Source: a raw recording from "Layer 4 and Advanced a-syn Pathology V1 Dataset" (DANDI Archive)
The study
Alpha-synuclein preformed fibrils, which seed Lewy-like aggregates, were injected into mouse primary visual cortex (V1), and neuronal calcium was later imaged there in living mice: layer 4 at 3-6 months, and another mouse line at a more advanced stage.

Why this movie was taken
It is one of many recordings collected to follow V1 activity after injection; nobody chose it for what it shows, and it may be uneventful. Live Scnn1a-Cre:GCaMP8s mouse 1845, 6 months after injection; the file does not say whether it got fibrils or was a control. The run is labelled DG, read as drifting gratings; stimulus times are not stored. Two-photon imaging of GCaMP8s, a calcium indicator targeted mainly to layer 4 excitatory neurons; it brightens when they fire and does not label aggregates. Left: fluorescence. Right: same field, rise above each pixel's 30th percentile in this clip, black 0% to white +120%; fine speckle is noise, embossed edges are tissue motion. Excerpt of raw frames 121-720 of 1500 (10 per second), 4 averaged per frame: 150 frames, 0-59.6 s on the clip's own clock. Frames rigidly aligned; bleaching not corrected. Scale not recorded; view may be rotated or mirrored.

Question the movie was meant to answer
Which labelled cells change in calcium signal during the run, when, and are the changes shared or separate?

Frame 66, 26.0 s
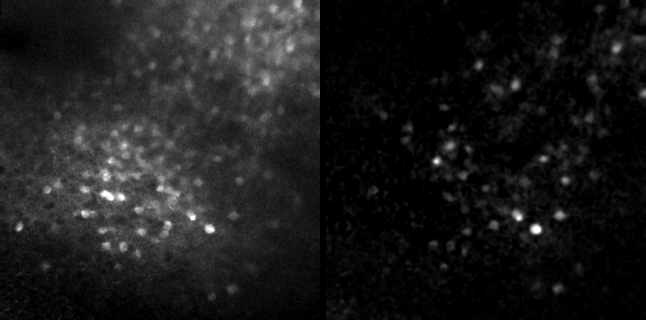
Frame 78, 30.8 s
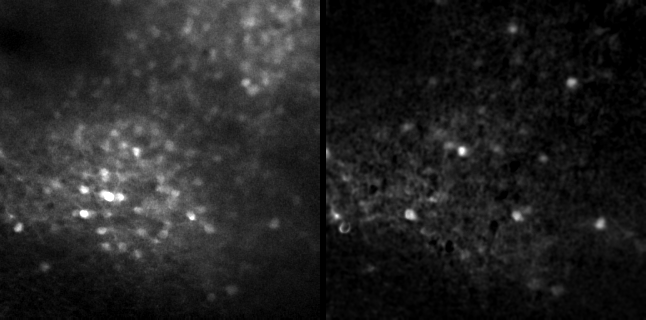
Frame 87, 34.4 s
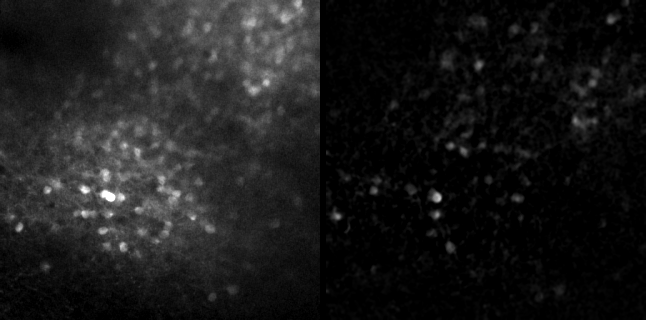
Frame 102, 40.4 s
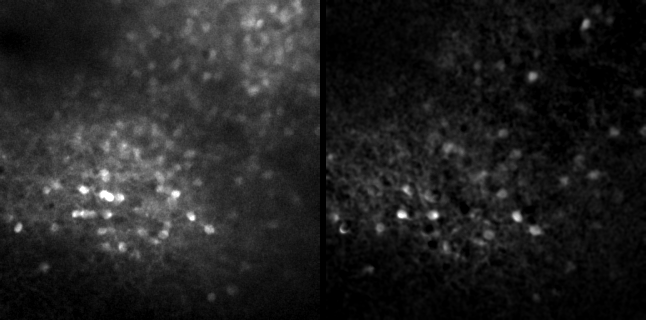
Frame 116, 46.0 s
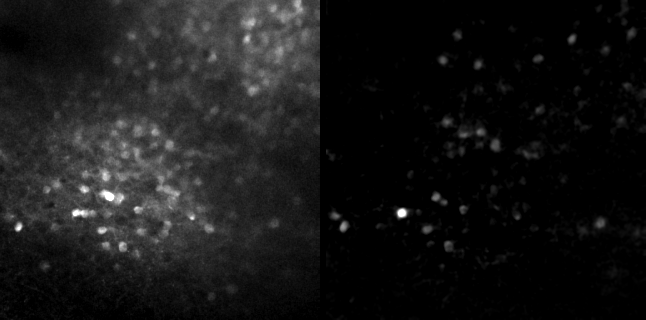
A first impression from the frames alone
The two labelled groups take the shared rise at different times, almost in alternation in some cycles. At 27.2 s the haze is mainly in the other group and at 28.8 s mainly in the dense group. The same order appears at 47.6 and 49.2 s, where the second frame is nearly dark in the other group. The averaged delay was measured at about 0.8 s, far longer than ordinary conduction across a cortical field. Possible causes are gratings reaching different receptive fields at different times, onset versus offset preference, or a slow travelling wave. A whole-field focus change would not by itself be expected to produce such an ordered delay.

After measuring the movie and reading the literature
Neighbouring patches of visual cortex answer each trial off-beat
In one mouse's visual cortex, during a rhythm that is probably a stimulus repeating every four seconds, 26 of 30 rhythm-locked cells in the upper part of the view peaked early and 29 of 31 in the lower part peaked late, about a second apart; the cause is untested.

What cannot be tested comes first: stimulus times, receptive fields, depth, area and injection status are not stored, so the cause of this timing split is open.

What is seen is a 4.0 s pulse in this movie. The 4 s locking is present in 5 of 5 grating runs and absent from the 1 spontaneous run; it is probably the trial period, though its phase relative to recording start varies by about 2.2 s between runs.

The first reader saw the haze brighten in one labelled group, then the other. The four cited frames bear this out, and the dense region's 4 s component lags by 0.65 s, in 15 of 15 cycles. A matched null stays within 0.15 s in 95% of draws. Because the boundary was chosen on the same data, the axis was re-chosen on half the cycles: the other half still gave 0.50 and 0.54 s.

Two parts of the description fail. The regions do not alternate: they correlate at 0.72 at zero lag, and both rise at frames 72 and 123. Nor do the groups own the timing: dim tissue follows its image row, in a smooth step near y = 116. Cells show it more clearly than haze. After neuropil subtraction, locked top and bottom somata are 1.07 s apart, with 26 of 30 top cells early and 29 of 31 bottom cells late; without selection, 39 of 46 and 42 of 53.

The lag sits mainly in the stimulus-rate response: 60 degrees at 0.25 Hz and 32 at its harmonic, while residual activity peaks at zero lag. It is not perfectly confined: slow fluctuations below 0.1 Hz also show a 19 degree lead, and the residual correlation is asymmetric. Folded waveforms differ in shape, so the number is not a conduction time. A two-waveform mixture beats a shifted wave only slightly, so a wave is unlikely, not excluded.

Averaging four raw frames blurs time to 0.4 s but treats all rows alike; gamma and display scaling leave 0.67-0.70 s, and the three thirds of the excerpt agree. In-plane motion regression leaves 0.60 s; axial motion and blood absorption remain partly open.

The split repeats in one of five other movies, the same mouse's second 6-month run, more weakly (0.48 s; 19 of 33 bottom cells late). It is not seen at 3 months or in mouse 1160, and is small and reversed in mouse 1998. Fields did not register, so nothing follows about alpha-synuclein.

The simplest inference is that neighbouring territories see or prefer different parts of a trial. Position-dependent response phase is the basis of retinotopic mapping (PMC5218535). What remains is a modest new instance in one mouse.

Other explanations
1. Slow travelling wave (about 7%). For: ordered phase; a 19 deg lead at 0.02-0.08 Hz and the residual asymmetry. Against: plateaus in the profile; residual peak at zero lag; differing waveforms. Mixture of two waveforms beats a time-shifted wave on held-out cycles only slightly (0.00512 vs 0.00538; no shift 0.00642), not decisive.
2. Motion or focus (about 3%). In-plane shifts have at most 2% of power at 4 s, but sharpness has 12-18% and motion terms explain 16-22% of haze variance. Lag after regression 0.60 s. Axial motion cannot be tested directly.
3. Monitor light leak (about 2%). Absolute amplitude is proportional to brightness, intercept -0.4, r 0.89; a leak would be additive.
4. Acquisition and processing (about 1%). Raster order is at most 0.1 s. Four-frame averaging gives 0.4 s bins and treats every row alike, so it blurs but cannot order regions; gamma, clipping and dF/F display do not matter (0.67, 0.68, 0.70 s for 8-bit, linear and right-panel values). A 60 s excerpt could mislead, but all three thirds agree. Aliasing from a drift rate near 2.25 or 2.75 Hz is heavily attenuated by averaging but not excluded without the stimulus file.
5. Stimulus-locked blood absorption (about 5%): may add to haze, not excluded; locally corrected somata still differ.
6. Alpha-synuclein pathology (about 5%): 6 but not 3 months in one mouse, fields not matched, injection unknown.
7. Chance or hand-picked cut: opposed by the null and held-out axis test.

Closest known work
NEAREST: PMC5218535 (opened, passages), extended retinotopic map of mouse cortex. Same: response phase at the stimulus frequency varies with cortical position; it warns that a global transient can shift phases. Differs: widefield, moving checkerboard meant to sweep the visual field. Left as new: only a descriptive instance, a step-like phase split in both somata and haze during a run labelled DG, in one mouse.
PMC5519560 (opened, passages): V1 layer 2/3 neuropil to moving gratings, coherent to at least 200 um. Same: strong shared neuropil response. Differs: passages read report no timing split between patches.
PMC9072422 (opened, passages): ON/OFF domains in mouse V1. Same: neighbouring patches of differing response type. Differs: sparse noise; median areas 5750-8520 um2, while our scale is unknown.
PMC8643497 (opened, passages): alpha-synuclein seeding and cortical circuits; the passages searched show no V1 grating timing.
PMC6971207 (not opened; abstract): layer 4 V1 imaging with phase-reversing gratings, about plasticity.

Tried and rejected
Alternation: rejected (r 0.72). The two labelled groups as carriers: rejected. In-plane motion as cause: rejected. Additive light leak: rejected. Display scaling: rejected. Hand-picked axis: held-out test passed for this movie. Lag strictly confined to the stimulus frequency: my earlier wording, narrowed, because of the 0.02-0.08 Hz lead and residual asymmetry. Repeat in the second 6-month run: kept but weakened (19 of 33 bottom cells). Field registration: inconclusive. Mixture vs shift: not decisive. A check failed from a name clash; rerun as a check.

